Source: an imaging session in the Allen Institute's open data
# Interneurons that running turns up quieten after a rewarded response

In the visual cortex of this mouse, about a quarter of the inhibitory neurons doubled their fluorescence, as a group, when the animal ran. One might expect such cells to be excited by the liveliest moment of a task, when a thirsty animal sees its cue, licks and drinks. They did the opposite. Their activity climbed through long waits for water and fell within a second of its arrival. Around licks that earned nothing, it rose.

Alongside this signal, the inhibitory population kept a steady record of the screen. It reported which of four motionless gratings was showing for more than 20 seconds, and it went on doing so after the mouse lost interest in the task. Inhibition here followed both the image and the animal's condition, and the two signals had different distributions in depth.

## The circuit and the experiment

Inhibitory interneurons in primary visual cortex (V1) control when and how strongly their excitatory neighbours fire. Parvalbumin (PV) cells mainly inhibit cell bodies, and somatostatin (SST) cells mainly inhibit dendrites. Cells expressing vasoactive intestinal peptide (VIP) mainly inhibit other interneurons. Their subtypes differ systematically in how they follow arousal (Bugeon et al., 2022, PMC9279161). In this six-month-old female, the calcium indicator jGCaMP8s was targeted to all inhibitory classes together, so any cell type named below is a guess from behaviour.

The account rests on 636 cell bodies in seven planes, 77 to 338 µm below the surface, spanning roughly lower layer 1 to the top of layer 4. Each plane was 400 µm wide and was imaged about 9.5 times a second for an hour. An eighth, shallower plane was too dim to use. Activity is given as ΔF/F, the percentage by which fluorescence exceeds a cell's baseline. Differences are given in percentage points.

The mouse was at the first operant stage of a change-detection task (Garrett et al., 2020, PMC7043888). A stationary grating stayed on the screen, with no blank gaps, and switched between vertical and horizontal (by the task's usual angle convention) after a median of 9 seconds. Licking promptly after a switch earned water. Licking early postponed the next switch, and the longest wait was 54 seconds.

For 30 minutes the mouse answered 112 of 118 changes, with a median delay of 0.49 seconds. Its spontaneous licking would have caught about a quarter. Then, having received about 1.1 ml, it quit, and answered only 7 of the remaining 187. It mostly sat still, apart from four bouts of running. The same cells therefore saw the same stimuli during work and during rest.

## 1. Grating changes and running weigh on different depths

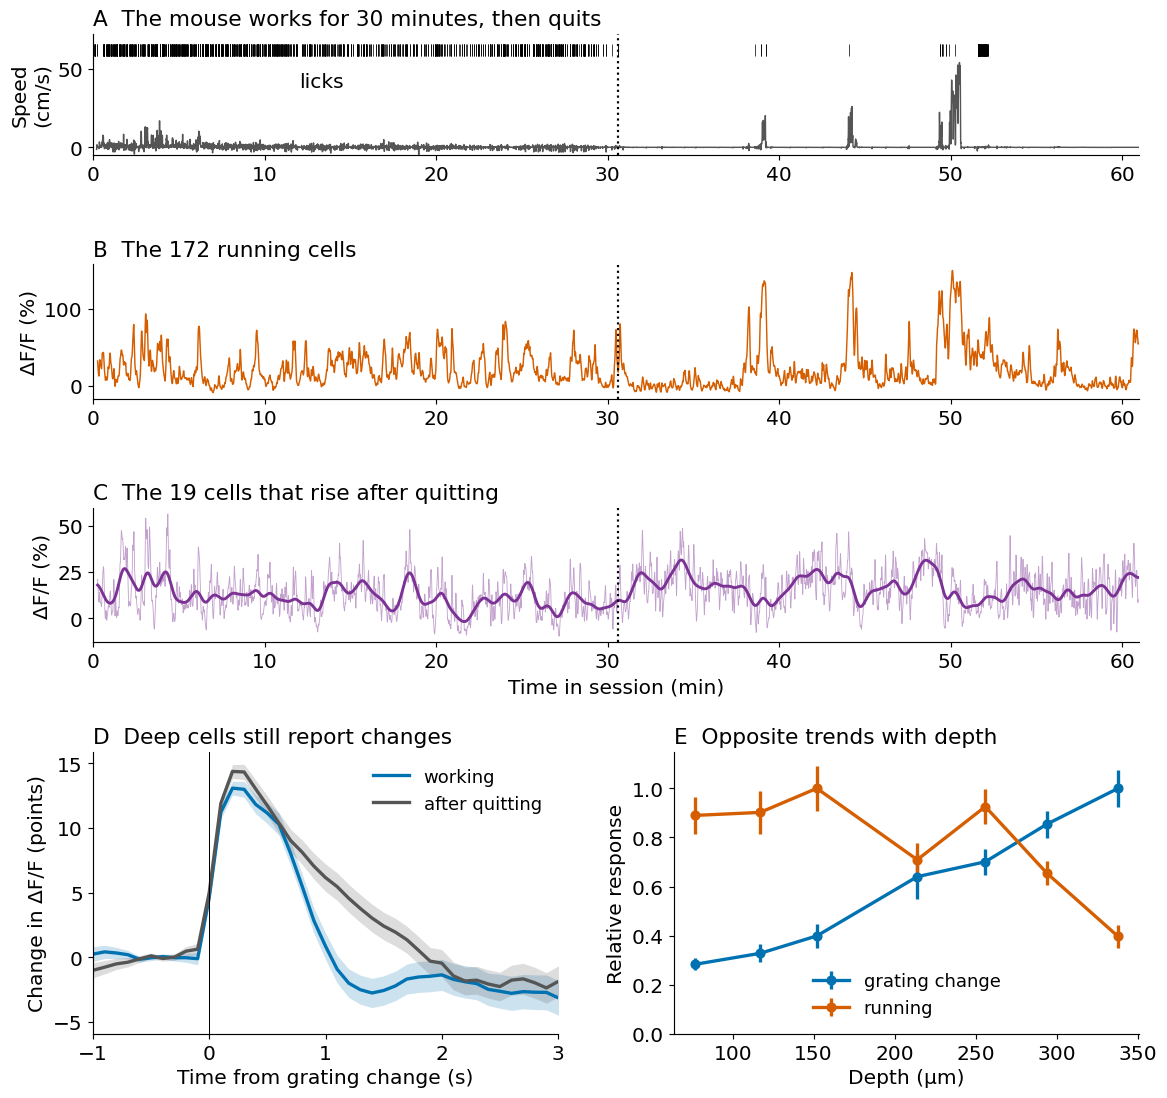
Most interneurons responded both to a change of grating and to running, but in different proportions (panel E above). A change drove a brief burst in 549 cells (86%) and suppressed 13. The burst grew steadily with depth, from 4 points at 77 µm to 15 points at 338 µm.

Running raised activity in 541 cells (85%) and lowered it in 17. Its effect stayed between about 50 and 65 points down to 256 µm, then fell to 26 points in the deepest plane. There were only 67 seconds of running to measure, but separate episodes recruited nearly the same pattern of cells (correlations of 0.93 to 0.96). Cells with large running responses tended to have small bursts (correlation −0.26). Differences in brightness alone would not produce these opposite trends.

I call the 172 cells that running lifted by more than 75 points the running cells. They are the upper end of a continuum. They made up 34% of cells down to 256 µm and 9% below that. They were identified only from the second half of the session, so their behaviour during the task is an independent observation.

The likely explanation is anatomical. Thalamic input is strongest in and near layer 4, where it recruits fast inhibition from PV cells. VIP cells are concentrated higher up and are strongly driven during locomotion. The running cells probably include many VIP cells, but may well include SST cells too, since running boosts SST responses to large gratings more than VIP responses (Dipoppa et al., 2018, PMC5946730).

## 2. A rewarded change lowers the running cells

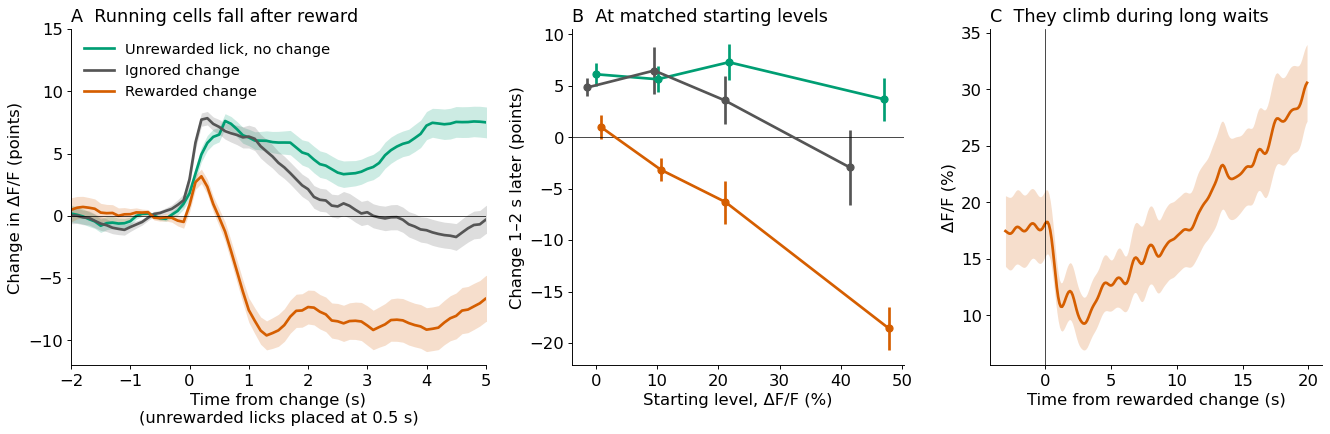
One to two seconds after a rewarded change, the running cells were 8.4 points below their preceding level (standard error 1.2, 109 trials), and on average they stayed down for several seconds (panel A). Individually, 130 of the 172 fell significantly and 3 rose. The remaining interneurons were mixed. About a third fell and a sixth rose, for an average fall of 1.1 points.

Neither the stimulus nor the licking did this alone. The same grating changes, ignored after the mouse had quit, raised the running cells by 4.3 points (146 trials). After unrewarded bouts of licking, with no change on the screen, they were up by 5.7 points (187 bouts). Those bouts moved the wheel as much as rewarded trials did, about 2 cm/s, which argues against body or brain movement as the cause. The fall was also about four times larger in the uncorrected fluorescence of the cell bodies than in the surrounding mesh of axons and dendrites, the neuropil.

Cells that start high have further to fall, but this does not explain the result. At equal starting levels, rewarded trials ended 13 points below unrewarded licks and 8 points below ignored changes (panel B). The fall did scale with prior activity, and was absent when the cells were already quiet. It resembles the removal of an ongoing drive.

Its timing followed the animal's response. In fast, middling and slow trials, the first lick came at 0.36, 0.50 and 0.68 seconds. The trough came at 1.20, 1.35 and 1.55 seconds, each about 0.85 seconds later. Fourteen free drops that the resting mouse did not lick produced no detectable fall.

Reward is not the whole explanation. Rewarded and ignored trials already differed before the typical lick. The grating also mattered: the fall was about 12 points and lasting after a switch to vertical, but 4 points and over within three seconds after a switch to horizontal. Either way, rewarded trials ended about 12 points below ignored switches to the same orientation. Because the working mouse missed so few changes, detecting the cue cannot be cleanly separated from drinking.

The sign is unexpected if these are VIP cells. During early learning of an auditory task, reward activated most VIP cells across the cortex, including V1 (Szadai et al., 2022, PMC9683790). This mouse was already answering 95% of changes, so it probably expected water after one. My guess is that the running cells receive a cholinergic or top-down drive while the animal seeks water, and that drinking interrupts it. Active inhibition by SST cells could give the same result.

## 3. The same cells climb during long waits

In the 30 waits that lasted more than 20 seconds, the running cells rose from 11% just after the reward to 28% at 17 to 20 seconds (panel C above). They rose in 25 of the 30. These waits began unusually low (other rewards left the cells at 17%), so much of the rise was a return to the working average of 22%. The other interneurons climbed too, from 7% to 14%.

The climb did not need ongoing movement. In moments with no licking and a nearly motionless wheel, the running cells averaged 13% shortly after a reward and 35% once 20 seconds had passed. This relation to elapsed time was stronger than in any of 1,000 time-shifted comparisons.

They were nevertheless a poor clock. Among all 49 waits longer than 12 seconds, only 25 showed a rise by the twelfth second. Their level just before a change did not predict how quickly the mouse answered (rank correlation −0.02).

VIP cells are known to ramp up between familiar images, and further when an expected image is omitted (Garrett et al., 2020). The climb here lasted tens of seconds, in front of an unchanging screen. It may reflect arousal accumulating over failed attempts, since about seven in ten unrewarded bouts left the cells higher. Cause could also run the other way, because a restless mouse licks early and so lengthens its own wait. Pupil size was not available to help decide.

## 4. Quitting spares the visual burst and briefly lowers the background

When the mouse stopped answering, its interneurons went on detecting the changes (first figure, panel D). The 262 cells at 256 µm and deeper produced a burst of 12.3 points during work and 13.4 points afterwards, a difference within chance. The burst did end sooner during work, at about the time the running cells fell. The deep cells' average rose on 157 of the 160 changes that the mouse sat through without licking or running. Across all depths the burst was slightly larger after quitting, 9.6 against 8.0 points, and the same cells carried it (correlation 0.87). The mouse probably stopped because it was sated, with the sensory evidence still available in V1.

Background activity did change. Between still moments in the minutes before and after quitting, the running cells dropped from 17% to about zero, and well over a hundred cells fell by more than 10 points. The lull lasted only about seven minutes. In still moments of the final 20 minutes the running cells were back at 14%, although the mouse had not resumed work. Swings involving as many cells also occurred within the working period, so the drop is not a reliable mark of disengagement.

Nineteen cells moved the other way, from 7% to 21% (first figure, panel C). More than half lay in the two shallowest planes. In still moments, all 19 were also more active in the final 20 minutes than early in the task, stretches that played no part in selecting them. That margin was smaller, 8 points, and only 3 with moments of movement included. Running, which lifted the median interneuron by 39 points, did not typically lift them above their resting level. Several subtypes, including some PV and Lamp5 cells, are known to be most active in quiet, synchronized cortex (Bugeon et al., 2022). These cells may be among them.

## 5. A motionless grating leaves a lasting pattern, stronger for horizontal bars

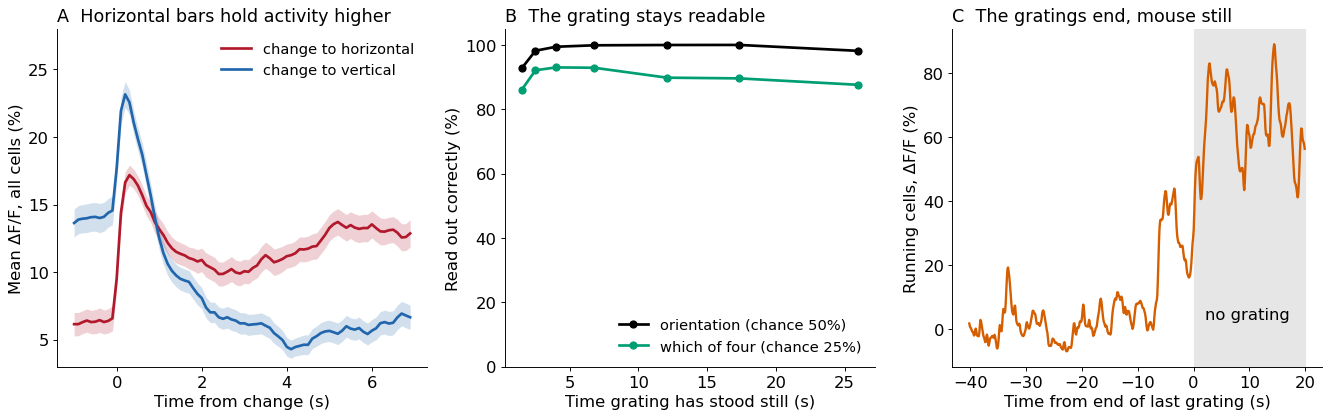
After the burst, the population settled at a level that depended on the grating (panel A). Three to eight seconds after a change, 415 cells were significantly more active with horizontal bars and only 38 with vertical bars, a ratio of 11 to 1. Mean activity was 14% against 8% during work, and 11% against 4% during rest. Licking and wheel movement were nearly identical for the two orientations. The initial burst was much more even, at 10 points for horizontal and 8 for vertical.

The pattern hardly faded (panel B). Each orientation came in two versions, making four gratings. One second of population activity identified the grating correctly 93% of the time at 3 to 8 seconds, on trials not used to build the readout. Beyond 20 seconds it was still right 88% of the time, and right about orientation 98% of the time. A readout built from the working mouse identified 92% of gratings in the resting mouse.

Many interneurons are thought to pool input from nearby excitatory cells with assorted preferences. Pooling would cancel individual preferences and preserve any bias that the neighbourhood shares. A modest excess of horizontal drive could thus become an almost unanimous preference among inhibitory cells. Excitatory cells were not recorded, so this is a hypothesis, and suppression by vertical bars could contribute as well.

The shared bias need not be for orientation itself. One horizontal grating had twice the other's advantage over the vertical pair, so where the bars and edges fell on this small patch of the visual map may matter too.

Small eye movements may keep the image from fading. They are an unlikely source of the bias, because head-fixed mice move their eyes mainly horizontally (Meyer et al., 2020, PMC7284311), which should refresh vertical edges most.

## 6. Preferences between gratings of the same orientation shift across the cortex

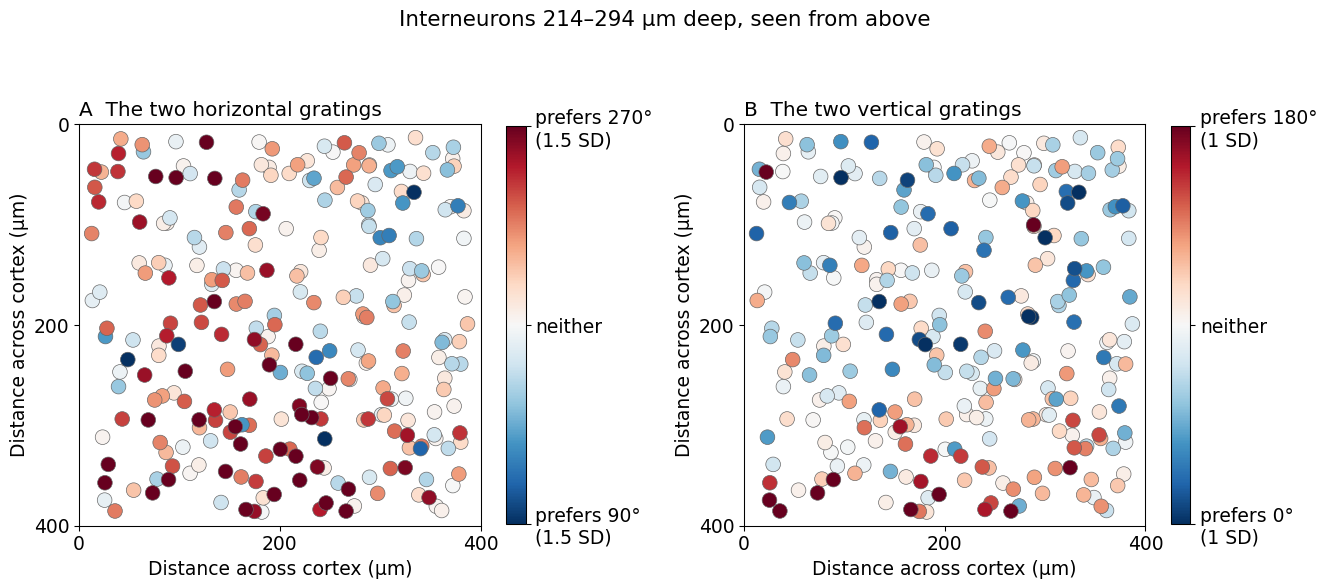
The two versions of each orientation differed by a half turn: 90° and 270° for horizontal, 0° and 180° for vertical. Turning a stationary grating upside down preserves its orientation but can move its light and dark bars. A cell that signalled only orientation would treat the two alike. Yet 304 cells (48%) distinguished the horizontal pair in their sustained activity, three quarters of them favouring 270°, and 128 (20%) distinguished the vertical pair. The horizontal distinction was commonest at 214 to 294 µm, where 60% of cells made it, compared with 35% above.

At those depths the preferences formed a coarse map. In the quarter of cells at one end of the field, 46 preferred the 270° grating and 6 preferred its twin. At the other end, about 280 µm away, the two camps were roughly even. The vertical pair reversed outright along a different direction, from 24 against 5 to 2 against 15.

Both gradients were moderate, with correlations between position and preference of 0.36 and 0.38, and locally the preferences were intermingled. Cells within 50 µm of each other agreed about 60% of the time, only a few points more than any two cells. Both gradients beat shuffled cell positions (p about 0.001) and appeared separately during work and rest. The neuropil carried similar maps, but the cell bodies kept theirs when the neuropil signal was subtracted in full.

V1 holds an orderly map of visual space, so the simplest reading is that these cells carry a blurred imprint of the bars themselves. Neighbours look at roughly the same patch of screen, and would share a bias toward whichever bar or edge falls there. The poorer distinction between vertical twins would fit sideways eye movements smearing the position of vertical bars.

Two observations count against a simple imprint. The gradients were about 37° apart (95% interval 13° to 63°), whereas perpendicular bars on an undistorted map would give 90°. The horizontal gradient was also undetectable in the upper three planes and the deepest one. Receptive fields were not measured, so the map is better established than its explanation.

## 7. Interneurons are active without a new stimulus, and few ignore the screen

When the last grating ended, the running cells rose to 65% and stayed high for the remaining 20 seconds, although the mouse neither ran nor licked (third figure, panel C). That is about half their level during running, and above any equally long stretch of rest. Across the population, the pattern resembled the one produced by running (correlation 0.68) and was unlike the burst after a change (−0.24).

High-contrast drifting gratings are known to suppress many VIP cells (Millman et al., 2020, PMC7591255), so removing the grating may have released them. This happened only once, however. The cells had begun to rise about six seconds earlier, and they reached only 25% in the grating-free period that opened the session.

The deep cells could also burst with no change on the screen. Around unrewarded licks they rose by 10 points, close to the 12 points evoked by a real change. The cells involved only partly overlapped. The lick pattern correlated at 0.41 with the response to ignored changes, whereas answered and ignored changes correlated at 0.79. The lick burst was similar on vertical and horizontal bars, which favours a movement or arousal input over sideways slip of the image. The total amount of deep inhibitory activity therefore says little about whether the screen changed or the mouse moved.

Only 3% of cells showed neither a response to changes nor a preference among the gratings. Nearly all of those were modulated by running.

## What this circuit appears to do

In this one mouse, on one day, V1 interneurons carried three overlapping signals. A brief burst, strongest at depth, marked each change whether or not the animal acted on it. A sustained pattern reflected the orientation of the bars and probably their position. A slower signal, strongest in the cells that follow running, built up during long waits and fell after rewarded responses.

If the running cells are largely VIP cells, their climb could release excitatory dendrites from SST inhibition as the animal waits, and drinking could restore it. Yet only 15 interneurons fell significantly during long waits while about 380 rose, so there was little sign of a suppressed SST population. Molecular identification of these cells, together with trials in which a correct lick earns no water, would test the idea.

